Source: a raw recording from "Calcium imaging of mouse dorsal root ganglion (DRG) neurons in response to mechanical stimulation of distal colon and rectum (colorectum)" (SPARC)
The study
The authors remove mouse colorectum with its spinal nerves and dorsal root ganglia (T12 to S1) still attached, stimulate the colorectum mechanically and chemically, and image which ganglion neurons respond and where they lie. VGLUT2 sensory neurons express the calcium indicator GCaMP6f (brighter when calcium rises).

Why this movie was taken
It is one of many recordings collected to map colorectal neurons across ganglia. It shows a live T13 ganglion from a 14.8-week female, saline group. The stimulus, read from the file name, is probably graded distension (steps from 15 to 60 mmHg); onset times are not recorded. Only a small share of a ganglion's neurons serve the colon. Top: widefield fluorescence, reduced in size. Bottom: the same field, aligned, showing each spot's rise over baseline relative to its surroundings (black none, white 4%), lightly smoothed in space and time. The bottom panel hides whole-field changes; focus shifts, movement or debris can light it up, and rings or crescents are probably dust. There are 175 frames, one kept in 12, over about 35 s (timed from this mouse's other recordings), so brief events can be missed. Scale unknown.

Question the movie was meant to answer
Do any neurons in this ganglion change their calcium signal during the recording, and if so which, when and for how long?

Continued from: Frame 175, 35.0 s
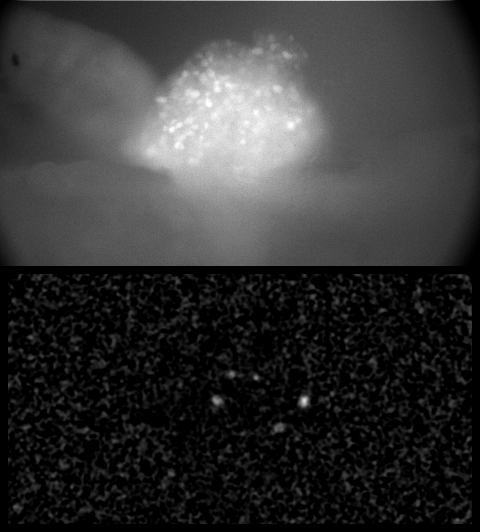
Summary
Sensory neurons in the T13 ganglion send one axon branch to a target such as the colon. Spikes that reach the soma open calcium channels, so GCaMP6f brightens, then dims as pumps and buffers clear the calcium. Most somata stayed quiet. The inner neuron was already raised at 0 s, held until about 5 s and faded by about 9–10 s. The outer neuron stepped up from about 0.4 s and burst repeatedly until about 14 s. The third neuron, between them, rose by about 7% at 3.2–4.0 s, stayed high to about 17 s, sank slowly with small rebounds at 22.5 and 25.7 s, and rose again at 29.2 s; it never quite returned to its opening level. The flank neuron gave brief bursts at about 2.4, 3.6, 5 and 12.5 s, then volleys from about 24.3 s to the end. A lower-flank soma rose in two steps by 11.7 s and stayed up, and two somata on the opposite side joined late. Repeated spiking is the likeliest cause; its trigger is unknown.

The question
Yes, some neurons change their calcium; the movie answers this clearly for four cells and probably for three more. The inner neuron was raised from at least 0 s to about 9 s (0.0 and 6.2 s frames). The outer neuron was active from about 0.5 to 16 s, with dips (12.3 s frame). The third was raised from 3.2 s to the end, strongest at about 4–17 s and from 29.4 s; the relative-rise view hides its weaker part because its baseline for this cell is high. The flank neuron burst early (4.8 and 12.9 s frames) and from about 24.3 s to the end (35.0 s frame). One opposite-side soma rose weakly from about 16–17 s, the other from about 27 s. The lower-flank soma's lasting rise of about 3% is probably neuronal, since its surroundings stayed flat. Without stimulus times, the movie cannot show that distension caused any of this.

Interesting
1. The balance of activity shifted, but not to a separate group. The inner and outer neurons did not return after the lull, while the flank and third neurons joined both episodes. In three other recordings of this ganglion, two of probable distension and one of mucosal flow, a soma at the flank neuron's position also fired irregular bursts, which suggests ongoing discharge or broad sensitivity. The outer neuron's position was active in only one of them, late, and the inner neuron's in none. I am confident of the shift, not of its cause. Repeated, time-stamped distension, with stimulus-free recordings, would test it.

2. The outer neuron burst at uneven intervals, rebounding near 6.6, 8.2 and 11.5 s, and its first plateau carried small peaks about 0.8 s apart. In a similar preparation single spikes usually give over 3% and recover in 1–2 s (PMC6513768), so those peaks could be single spikes or short volleys; with one frame in 12 kept, the spacing is only apparent. Gut contractions or intrinsic discharge could drive this. Recording colon pressure at full frame rate, then relaxing the muscle or blocking nerve conduction, would separate them.

3. The outer and third neurons rose broadly together three times, then diverged after about 14 s. Shared wall tension or chance could explain this. Coupling through satellite glia is less likely, since none of 148 neurons was dye-coupled in 3-month-old mice (PMC9916822). My confidence in a link is low. Correlation over longer, unskipped recordings, with and without gap-junction blockers, would test it.

